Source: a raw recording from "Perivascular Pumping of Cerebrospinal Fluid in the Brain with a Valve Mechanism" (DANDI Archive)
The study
The authors image penetrating branches of the middle cerebral artery in living mice at two depths (0 and 100 µm), and puff air on the whiskers to evoke functional hyperemia, the blood-flow response to neural activity. The project asks how arterial wall motion could move cerebrospinal fluid along the spaces around these vessels.

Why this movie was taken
It is one of many similar recordings, not chosen for what it shows, and may be uneventful. Male C57BL/6JRj mouse 310, 104 days old, recording 2, deeper plane (100 µm by session name; the file's stock text says 0 µm). One grayscale panel. FITC dye in the blood makes vessel lumens bright, so their width reports diameter; the fluid around the vessels is not labelled. The round profile near the centre is the penetrating artery in cross-section, with other vessels around it. Baseline 0-30 s, air puffs 30-60 s (protocol timing), no stimulus 60-91 s. 180 frames, each averaging 30 raw frames (about 0.5 s), so heartbeat pulsation is not resolved. Single plane, fixed contrast, enlarged 3x, scale not recorded; motion and bleaching not corrected. Comb-like edges would be a scan artefact.

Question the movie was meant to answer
Does the width of the artery's lumen change around the whisker stimulation, and if so when and how?

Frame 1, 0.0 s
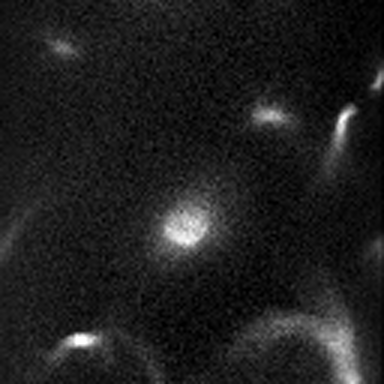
A penetrating artery is carrying blood down into the whisker-related cortex, and here it is cut across, so FITC-labelled plasma fills a compact, nearly round lumen near the centre. Its wall, an endothelial lining wrapped in contractile smooth muscle, is unlabelled, as is any fluid-filled space around it. The dim skirt around the lumen is therefore probably out-of-focus dye light from the vessel above and below the plane, not dye in the perivascular space. The short bright segments nearby are probably capillaries passing through the plane, while the wider, curved vessel could be a venule or an arterial branch; one frame cannot settle this.

In other work, smooth muscle holds such arteries partly constricted at rest, and active neurons, interneurons and astrocytes release signals that relax it. The lumen then typically widens within a second or two of whisker stimulation, lowering resistance and raising local flow. The air puffs due at 30 s will test that here, and a widening wall could also displace the surrounding fluid.

For now the artery is in its unstimulated baseline, perfused and open. Its edge is sharper on one side than the other, so later widths should be judged against this uneven outline. Its tone, and any spontaneous vasomotion, cannot be read from a single frame.

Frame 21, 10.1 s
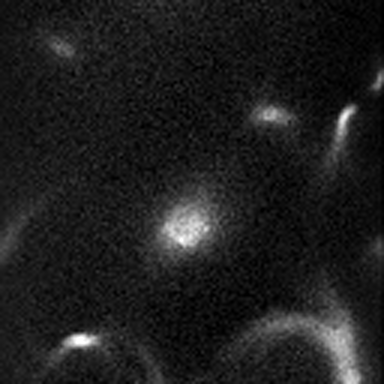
The artery holds a steady resting calibre through the first ten seconds of baseline. Its FITC-filled lumen keeps almost the same width and place, and the slight softening of its edge is no larger than the flicker between neighbouring frames. Constriction and relaxation in its smooth muscle are therefore probably close to balance, with no dilation or constriction large enough to resolve here. In other work, spontaneous vasomotion in cortical arteries cycles at roughly 0.1 Hz, so this stretch covers only about one cycle and cannot rule out small or slower oscillations.

The nearby capillaries stay perfused and in place. The wider curved vessel looks crisper at some moments and more diffuse at others, which is probably the brain shifting slightly through the focal plane rather than that vessel changing calibre. Similarly small changes at the artery's soft edge should not be read as wall motion.

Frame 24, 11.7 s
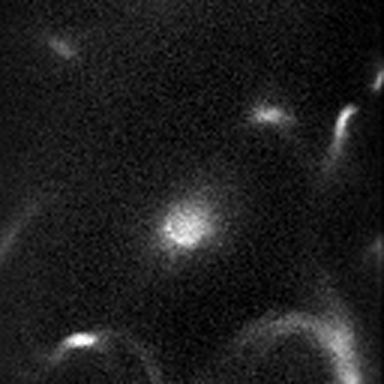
The artery keeps its resting calibre over these 1.6 s, with no resolvable change in smooth muscle tone. Its lumen stays nearly round and about equally wide, and the small differences along its soft upper edge come and go between neighbouring frames. This adds to the unstimulated reference, with about 18 s left before the scheduled puffs.

The curved vessel nearby grows slightly dimmer and more diffuse, most clearly around the point where its arch meets a fainter limb, without its walls moving clearly apart. Constriction or dilation would be expected to shift its edges, so a small axial shift of the tissue is the likelier cause, as suggested before. The sharp capillary segments hardly change, which means any such shift is small; a vessel running obliquely through the plane could still show it more.

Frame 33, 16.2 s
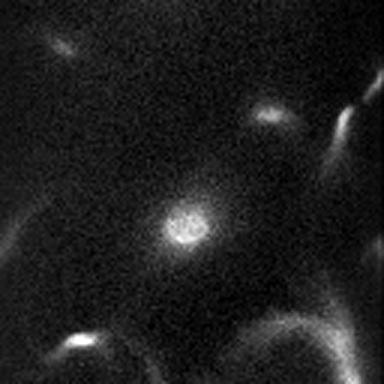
The tissue shifts slightly relative to the imaging plane by 16.2 s, while the artery shows no convincing change in tone. Its lumen keeps about the same width and place through most of the interval. In the last frame its outline becomes crisper and the dim skirt tightens, so it looks marginally more compact.

Slight smooth muscle constriction could do this, but the capillaries argue for movement. In the same frame, the hooked tip of one capillary segment straightens, and its neighbour shows a longer stretch of plasma-filled lumen reaching toward it. The two are probably parts of one capillary weaving through the plane. Flow would not redraw its path, but a small axial shift would bring a different stretch into focus. This supports the shift inferred earlier from the curved vessel, whose fainter limb is also better defined now.

A small constriction cannot be excluded from one frame. This is still baseline, before the scheduled puffs, so the change cannot be a response to them.

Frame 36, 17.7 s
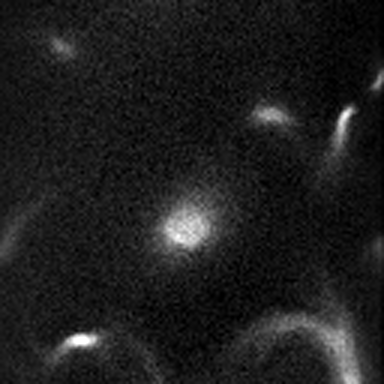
The tissue settles back toward its earlier position in the imaging plane, and the artery shows no clear change in tone. By 16.7 s the neighbouring capillary segment has already shortened. The hook then returns at the tip of its partner, while the curved vessel's fainter limb fades. Over the same frames, the artery's upper edge softens and its dim skirt broadens again, but its bright core stays about as wide.

This reversal weakens the case for the slight constriction considered at 16.2 s, because the artery's crisp outline came and went with the capillary's path. Relaxing smooth muscle would widen the lumen but would not redraw a capillary some distance away. The cause of the shift is not visible; a brief body movement is one possibility, since regular breathing would probably be largely averaged out within each half-second frame. Any puff response should therefore outlast such excursions and widen the core itself, not just the skirt.

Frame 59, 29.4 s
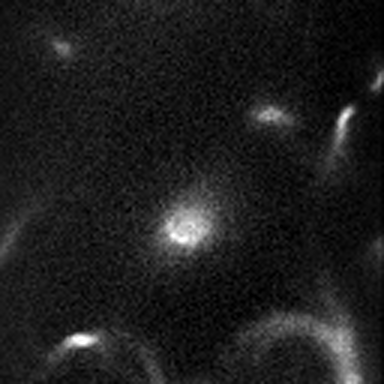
The artery reaches the end of its baseline with its resting tone essentially unchanged. Its lumen widens very slightly, by roughly 2-3% around 23-26 s, and is back at its average baseline width by 29.4 s, so no large or lasting dilation or constriction precedes the puffs due at 30 s. A change this small could be weak vasomotion or a slight change of focus. Baseline now spans nearly three cycles of the roughly 0.1 Hz vasomotion described in other work (PMC12096159), and no oscillation larger than this appears.

The lumen stays crisp along its lower side and diffuse along its upper side, which probably means the artery descends at a slight tilt. By 29.4 s plasma signal looks patchier, brightest along the lower rim, but the outline does not widen with it, so this is not evidence of wall movement.

The neighbouring capillary keeps its hooked tip, so the shift seen at 16.2 s does not clearly recur. The curved vessel only varies slightly in sharpness.

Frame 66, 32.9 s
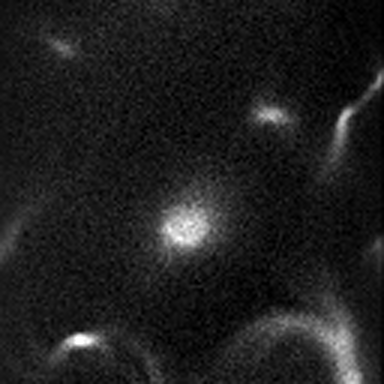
The artery shows no resolvable dilation in the first three seconds after the puffs were due to begin. Its bright core stays about as wide through 32.9 s, and its patchy plasma signal evens out without the outline spreading. In other work, smooth muscle often begins to relax within a second or two of whisker stimulation, so the response here may be small, delayed or absent.

At 32.9 s the two neighbouring capillary segments join through a thin plasma-filled link, supporting the earlier inference that they are one vessel. The upper-left capillary also looks more elongated, and the artery is slightly crisper and marginally displaced. This resembles the excursion at 16.2 s, so a small tissue shift is the likeliest cause. The puff could have made the mouse move, but a similar shift occurred in baseline. Plasma refilling a stretch blocked by a blood cell could also open the link, but would not explain the other changes.

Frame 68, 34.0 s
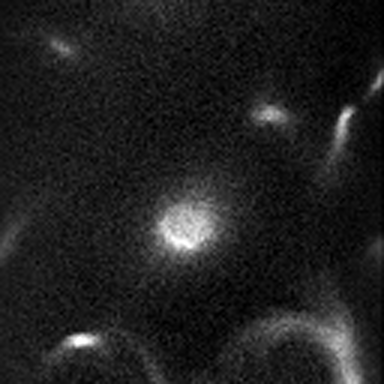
The artery appears to begin dilating between 32.9 and 34.0 s, probably as its smooth muscle relaxes in response to the whisker puffs. Its bright core, not just the skirt, widens from frame to frame, and its left, right and lower edges all move outward, so this is more than a sideways displacement. A rough reading is 15-25% wider than at 32.9 s. That would lower resistance and push the wall toward the surrounding fluid, which is unlabelled and not seen.

Tissue movement may contribute: the thin capillary link present at 32.9 s has broken again by 34.0 s, so the tissue is returning through the plane. However, the core is already wider at 33.4 s, while that link is still mostly visible. The curved vessel and other capillaries do not widen similarly, which favours a change in the artery itself. If the dilation persists, its onset is about 3-4 s after the scheduled start, somewhat slower than typical.

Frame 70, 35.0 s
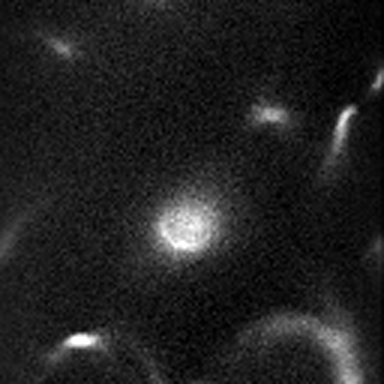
The artery completes its rapid dilation by 35.0 s, so its smooth muscle goes on relaxing through this second, though more slowly. The plasma-filled lumen widens from about 18% above its baseline width at 34.0 s to about 20-23% at 35.0 s. Nearly all of the widening therefore takes place within about 2 s, a speed that fits active relaxation of the wall rather than slow drift.

The neighbouring capillary segment lengthens briefly at 34.5 s, then shortens as its partner's hooked tip returns, so the tissue makes one more small shift and then settles. At 34.5 s that capillary shows about as much of its connecting stretch as it did at 16.2 s, which suggests a similar depth, yet the artery is about 20% wider than it was then. This makes real dilation much more likely than a focus effect. The compact look at 32.9 s does not inflate the estimate, because the artery was then at its baseline width.

The curved vessel grows fainter and more diffuse without clearly widening, as in baseline. Whether the artery has reached a peak or only a pause cannot yet be told.

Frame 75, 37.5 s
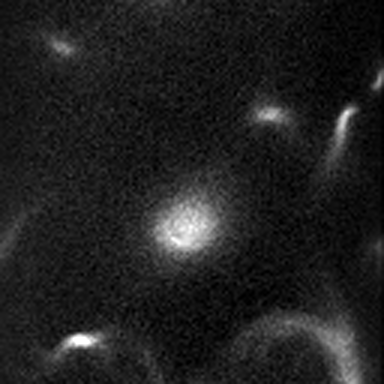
The artery passes its peak and begins to narrow by 37.5 s, as smooth muscle regains tone although puffs are still scheduled. Its lumen stays about 20-23% above baseline width from 35.0 to 36.5 s, then falls to about 17% by 37.5 s. The early wide state therefore lasts only about 2 s before it starts to decline. In awake mice, arterioles also peak within the first 5 s of whisker stimulation, but then widen further if it lasts 30 s, a late phase that depends partly on astrocyte calcium (PMC9780254). No such second rise is visible here so far, and astrocytes are not labelled.

The neighbouring capillary keeps its hooked tip throughout, so the tissue stays near its baseline depth while the artery is wide and while it starts to narrow. The dilation has also lasted roughly 4 s, far longer than the brief tissue excursion at 16.2 s. Both points favour true changes in the wall over focus.

The curved vessel becomes more diffuse without clear widening, as before.

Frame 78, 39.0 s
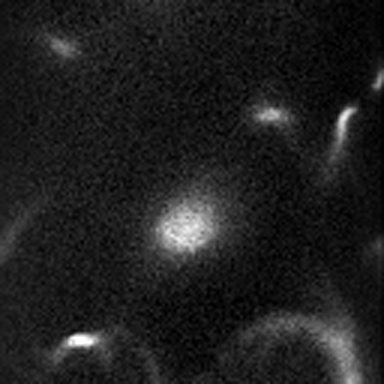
The artery continues to give back its dilation between 37.5 and 39.0 s, as its smooth muscle regains tone while the puffs are still scheduled. Its lumen narrows from about 17% to about 14% above baseline width. The step is close to the flicker between frames, but it continues the decline that began after 36.5 s, so it is probably real. The artery remains clearly dilated. In other work, arterioles under anaesthesia often rise and then hold a plateau during sustained stimulation, whereas in awake mice the dilation grows (PMC9780254); so far this artery does neither.

Tissue movement does not readily explain the narrowing. The neighbouring capillary's hook stays pronounced and a second, faint limb appears on the bright lower-left capillary, which seems to be the opposite of the shifts at 16.2 and 32.9 s, when the hook straightened. Fading neuronal drive, fading dilator signals, or slow vasomotion riding on the response could each return tone this early, and the lumen alone cannot separate them.

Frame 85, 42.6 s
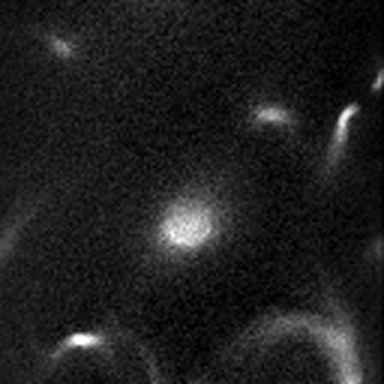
The artery loses about half of its remaining dilation between 39.0 and 42.6 s, so its smooth muscle is steadily regaining tone while the puffs are still scheduled. Its lumen narrows from about 14% to about 7% above baseline width. By about 41 s it has fallen to half of its peak dilation. The left, right and lower edges all draw inward, so this is a true narrowing rather than a sideways displacement, and the bright lower-left capillary barely moves.

A focus change may add a little, since the neighbouring capillary's hook varies and the lower-left capillary's faint second limb weakens. It is an unlikely main cause, because the earlier tissue excursion at 16.2 s changed the artery's width by no more than about 2%.

The gradual decline, against a rise that took about 2 s, is what would be expected if the signal that relaxed the muscle was brief and tone then returned passively over several seconds. Neural adaptation or puffs that were weaker or shorter than scheduled could produce such a signal; neither is recorded here. Nothing shows an abrupt constriction or a second dilation.

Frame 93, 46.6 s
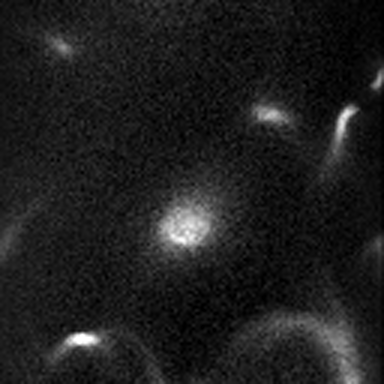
The artery keeps narrowing slowly through 46.6 s, so its smooth muscle is still regaining tone while the puffs are scheduled. Its lumen falls from about 7% to about 3-4% above baseline width, a change small enough to look like a steady calibre from frame to frame. More than four fifths of the peak dilation has now gone, so the artery is not holding a plateau; the decline is slowing as it nears resting width. This curve fits one brief dilation relaxing back over several seconds. It gives no sign of the late, sustained component that prolonged whisker stimulation produces in awake mice (PMC9780254).

The lower-left capillary's faint second limb becomes clearer again by 46.6 s, and the neighbouring capillary stays hooked, so the tissue has probably shifted slightly back toward its depth at 39.0 s. The artery does not widen again with it, which favours a real regain of tone over a focus effect. The curved vessel grows more diffuse without clearly widening, as before.

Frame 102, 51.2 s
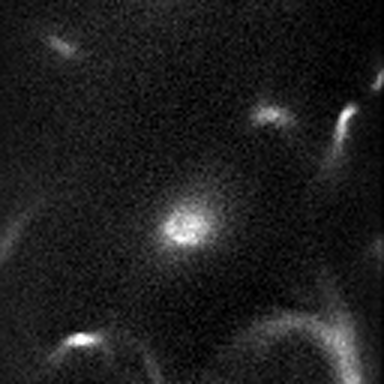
The artery returns to its resting calibre by about 50-51 s, so its smooth muscle has recovered its baseline tone some 9 s before the puffs are due to stop. Its lumen narrows through the last few percent, from about 3-4% above baseline at 46.6 s to within 1% of it at 51.2 s. The slightly more compact look of the last frame, mainly at its left and upper edges, is within the flicker and does not amount to constriction below rest.

The whole evoked dilation has therefore risen in about 2 s and decayed over about 15 s. Continued whisker input, if it was delivered, no longer holds the muscle relaxed. Possible reasons are adaptation of the neurons, fading of the dilator signal, or puffs that did not continue to drive the whiskers; the movie reports none of these.

A small focus change accompanies the last frame. The upper-left capillary becomes more elongated and the faint limb beside the lower-left capillary breaks up, while the neighbouring capillary keeps its hook, so the shift is smaller than those at 16.2 and 32.9 s. The curved vessel's fainter limb varies in clarity without its walls clearly moving.

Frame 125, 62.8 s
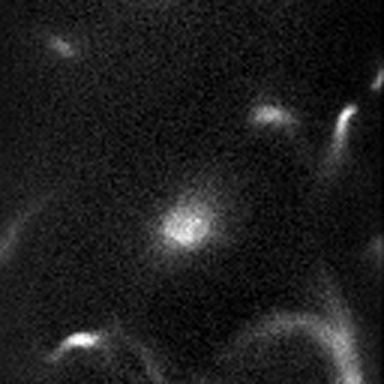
The artery rests at its baseline calibre through the last 9 s of scheduled puffs and the first 3 s after they were due to stop, so its smooth muscle is back at its resting tone throughout. Its lumen stays within about 1% of baseline width, less than the flicker between frames. The more compact look at 51.2 s does not develop into a constriction.

The scheduled end of the puffs leaves no mark on the artery: there is neither a recovery nor a response to stimulus offset. Nothing remained to recover, because the dilation had already gone about 9 s earlier. In awake mice, by contrast, arterioles often stay dilated or widen further to the end of a 30 s whisker stimulus (PMC9780254). Here the later puffs either no longer drove local neurons strongly enough to relax the muscle, or did not reach the whiskers effectively.

The lower-left capillary's faint second limb becomes more continuous and the upper-left capillary shortens, so the tissue has probably shifted slightly back from its 51.2 s depth.

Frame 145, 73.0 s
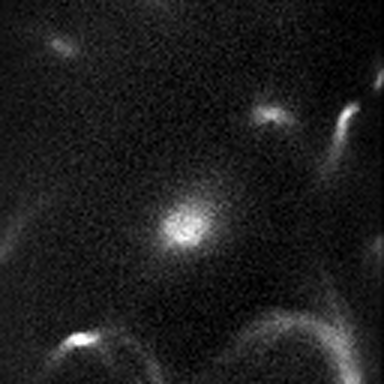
The artery stays close to its resting calibre up to 13 s after the puffs were due to stop, so its smooth muscle holds its baseline tone. Its lumen averages about 1-2% below the baseline mean from 62.8 to 73.0 s, no more than ordinary flicker for any one frame. A very mild constriction after the dilation is possible, but the difference is too small to separate from focus, especially as the lumen's lower edge and the tissue depth both drift slightly. There is no slow recovery still under way and no second dilation.

The tissue probably drifts slowly in depth meanwhile. The curved vessel's fainter limb fades, mostly late in the interval, while the lower-left capillary's second limb joins into a more continuous arch and the hooked capillary shows a longer lower stretch. Constriction of the fainter limb is less likely, because it loses signal without its walls clearly drawing together. Drift of this kind could account for the artery's one or two percent.

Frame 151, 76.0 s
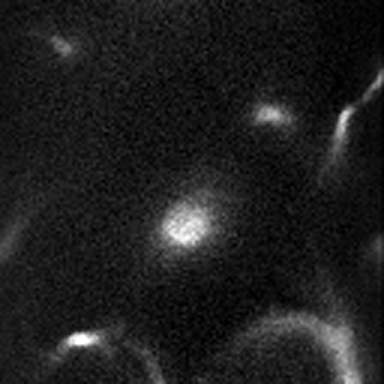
The artery stays close to its resting calibre to 76.0 s, about 16 s after the puffs were due to stop, with no resolvable change in smooth muscle tone. Its lumen remains about 2% below the baseline mean, with only a slightly crisper outline in the last frame.

The tissue instead makes another small excursion through the focal plane. The hooked capillary's partner lengthens toward it at 75.0 s, shortens at 75.5 s, and nearly joins it by 76.0 s as the hook straightens. By then the lower-left capillary's arch has broken up and the curved vessel is brighter where its limbs meet. Plasma refilling one capillary would not explain all of these together.

This resembles the shifts at 16.2 and 32.9 s, and no puff is scheduled now, so such movements probably do not need the stimulus. It also gives a depth-matched test. When the connecting capillary stretch appears, at 16.2, 32.9 and now 75-76 s, the artery is within about 3% of its baseline width; when the same stretch showed at 34.5 s, the artery was about 20% wider. Focus therefore did not make that dilation, and none of it remains now.

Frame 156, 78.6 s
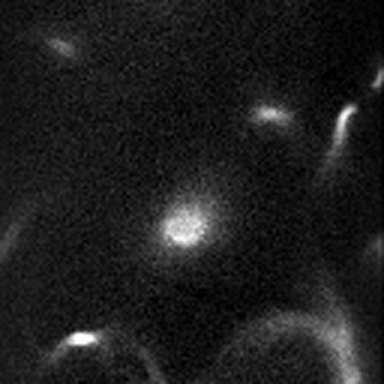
The tissue settles back from its brief excursion within about half a second, while the artery keeps its resting calibre about 18 s after the puffs were due to stop. By 76.5 s the hooked capillary has already separated from its partner, and the hook is back at 77.0 s. The lower-left capillary's arch is becoming continuous again over the same frames. The artery's lumen stays about 2% below its baseline mean through 78.6 s, with only its diffuse upper edge flickering, so its smooth muscle shows no resolvable change in tone.

This return is a useful control for the one at 32.9-34.0 s. There the lumen widened by nearly a fifth as the capillary link broke, whereas here a similar return leaves it no wider. Focus alone therefore cannot readily explain the earlier widening, which favours a real, stimulus-related dilation. The two excursions may differ in size, and the brain may have moved for the same reason in both, but movement by itself was not enough to widen the artery here.

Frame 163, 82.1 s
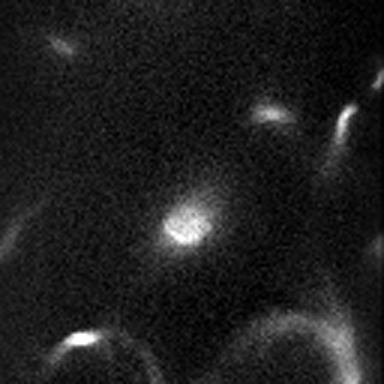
The artery keeps its resting calibre about 22 s after the puffs were due to stop, so its smooth muscle shows no resolvable change in tone. Its lumen averages about 2% below its baseline width; it looks slightly wider toward the right at 82.1 s, but a similar look at 79.6 s is gone by 80.1 s, so this is flicker rather than a second dilation. The plasma signal inside the lumen grows brighter and patchier without carrying the outline outward with it.

The tissue stays near one depth this time: the hooked capillary remains separate from its partner, and the lower-left capillary's arch persists. A focus change is therefore unlikely to be hiding a large constriction or dilation over these 3.5 s, although a change of a few percent could still be missed. The long return to rest after a single early dilation leaves no sign of a delayed response to the end of the puffs.

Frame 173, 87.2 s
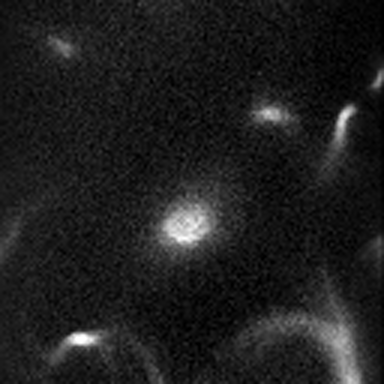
The artery holds its resting calibre to 87.2 s, about 27 s after the puffs were due to stop, with no resolvable change in smooth muscle tone. Its lumen stays within about 1-2% of baseline width. The plasma signal inside it is brightest near 83-84 s and weaker again by 87.2 s, and the bright lower-left capillary brightens and looks slightly broader at about the same time. The artery's outline does not follow, so this is more likely a change of depth or signal than dilation.

The tissue does make a small, brief excursion here. The hooked capillary's partner lengthens toward it at 83.6-84.1 s and then shortens, less than at 16.2, 32.9 or 76.0 s. By 87.2 s the lower-left capillary's arch weakens just beyond its bright segment, while the curved vessel's fainter limb becomes better defined and the hook persists, which fits a further slight shift in depth.

The long steady stretch at resting width shows that the early dilation ended completely, to within a few percent, and that neither the end of the puffs nor these tissue movements evoked another.

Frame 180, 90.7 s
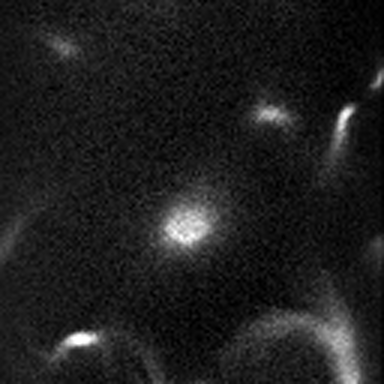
The artery ends the recording at its resting calibre, which it has kept since about 50 s, so its smooth muscle shows no lasting change in tone 31 s after the puffs were due to stop. Its lumen is within about 3% of its baseline width to 90.7 s, slightly on the narrow side, while the dim skirt above it loosens again. The tightening at 87.2 s was therefore not the start of a constriction. The curved vessel's fainter limb also blurs without its walls moving apart, and the hooked capillary keeps its shape, which fits a slight settling of the tissue in depth.

Over the whole movie, the artery dilates once. It begins to widen at about 33.4 s, some 3 s after scheduled puff onset, peaks 20-23% above baseline at 35-36 s, falls to half of that by about 41 s and is back at rest by about 50 s, while puffs are still scheduled. No separate recovery follows their end, because nothing was left to recover. One trial cannot exclude a spontaneous dilation that happened to coincide with the puffs, but nothing of comparable size appears in the baseline or after them.

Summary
A penetrating artery carries blood down into the cortex, and smooth muscle tone in its wall sets the lumen width, reported here by FITC-labelled plasma. The artery held its resting calibre through baseline, within about 2-3%. Its lumen began to widen at about 33.4 s, some 3 s after scheduled puff onset, and reached a peak 20-23% above baseline at 35-36 s, probably as smooth muscle relaxed.

The dilation did not last. The lumen narrowed steadily from about 37 s, had lost half of its gain by about 41 s and was back at resting width by about 50 s, while puffs were still scheduled. It then stayed within about 3% of baseline to the end, with no change at the scheduled puff end. Brief tissue shifts at 16.2, 32.9-34.5 and 75-76 s, and a smaller one near 84 s, altered focus without setting the artery's width. Perivascular fluid was not visible.

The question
Yes. The lumen widens once, early in the puff period: a rise of about 2 s to a peak of 20-23%, then a decay over about 15 s (time constant roughly 6 s). All sides of the lumen move outward, so this is not a displacement. Focus is an unlikely cause. A hooked capillary shows the same connecting stretch at 16.2, 34.5 and 75-76 s, which suggests similar depths, yet the artery is about 20% wide of baseline only at 34.5 s. A residual of a few percent, or a similarly mild narrowing after the response, cannot be separated from depth drift.

One trial cannot prove that the puffs caused the dilation. However, in four of five other recordings of this dataset, from this mouse and two others, the artery also begins to widen at about 33-34 s; in the fifth a weaker widening follows at about 35 s. Such shared timing favours a stimulus-locked response.

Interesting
1. The dilation ends while puffs are scheduled. In awake mice, arterioles peak within 5 s of whisker stimulation but widen further when it lasts 30 s, partly through astrocyte calcium (PMC9780254). That late phase is absent here, although all five other recordings show one or more further dilations while puffs were scheduled. The neural or dilator signal may have adapted in this trial, or later puffs may have been ineffective. Confidence is high for the early return, low for its cause. Logged puff times with neuronal and astrocyte calcium imaging would test it.

2. The onset delay of about 3 s recurs across mice. It could be a slow vascular response or puffs that really began after 30 s. Confidence is high for the shared timing, low for its origin. The recorded puff trigger would decide.

3. The tissue makes brief excursions with and without puffs, and one at 32.9 s immediately precedes the dilation. A startle or body movement could contribute, although the excursions at 16.2 and 75-76 s were followed by no widening. Confidence is high that the tissue shifts, low about why. Recording movement and pupil size would test it.

4. The curved vessel and capillaries show no clear widening when the artery does. The curved vessel's main limb changes by no more than about 4%, within its own flicker, so a dilation like the artery's would have been seen there. Capillaries are too narrow and too sensitive to focus to exclude a few percent. Active dilation may be concentrated in the artery. Confidence is moderate for the curved vessel, low for capillaries; smooth muscle labelling and volumetric imaging would test it.

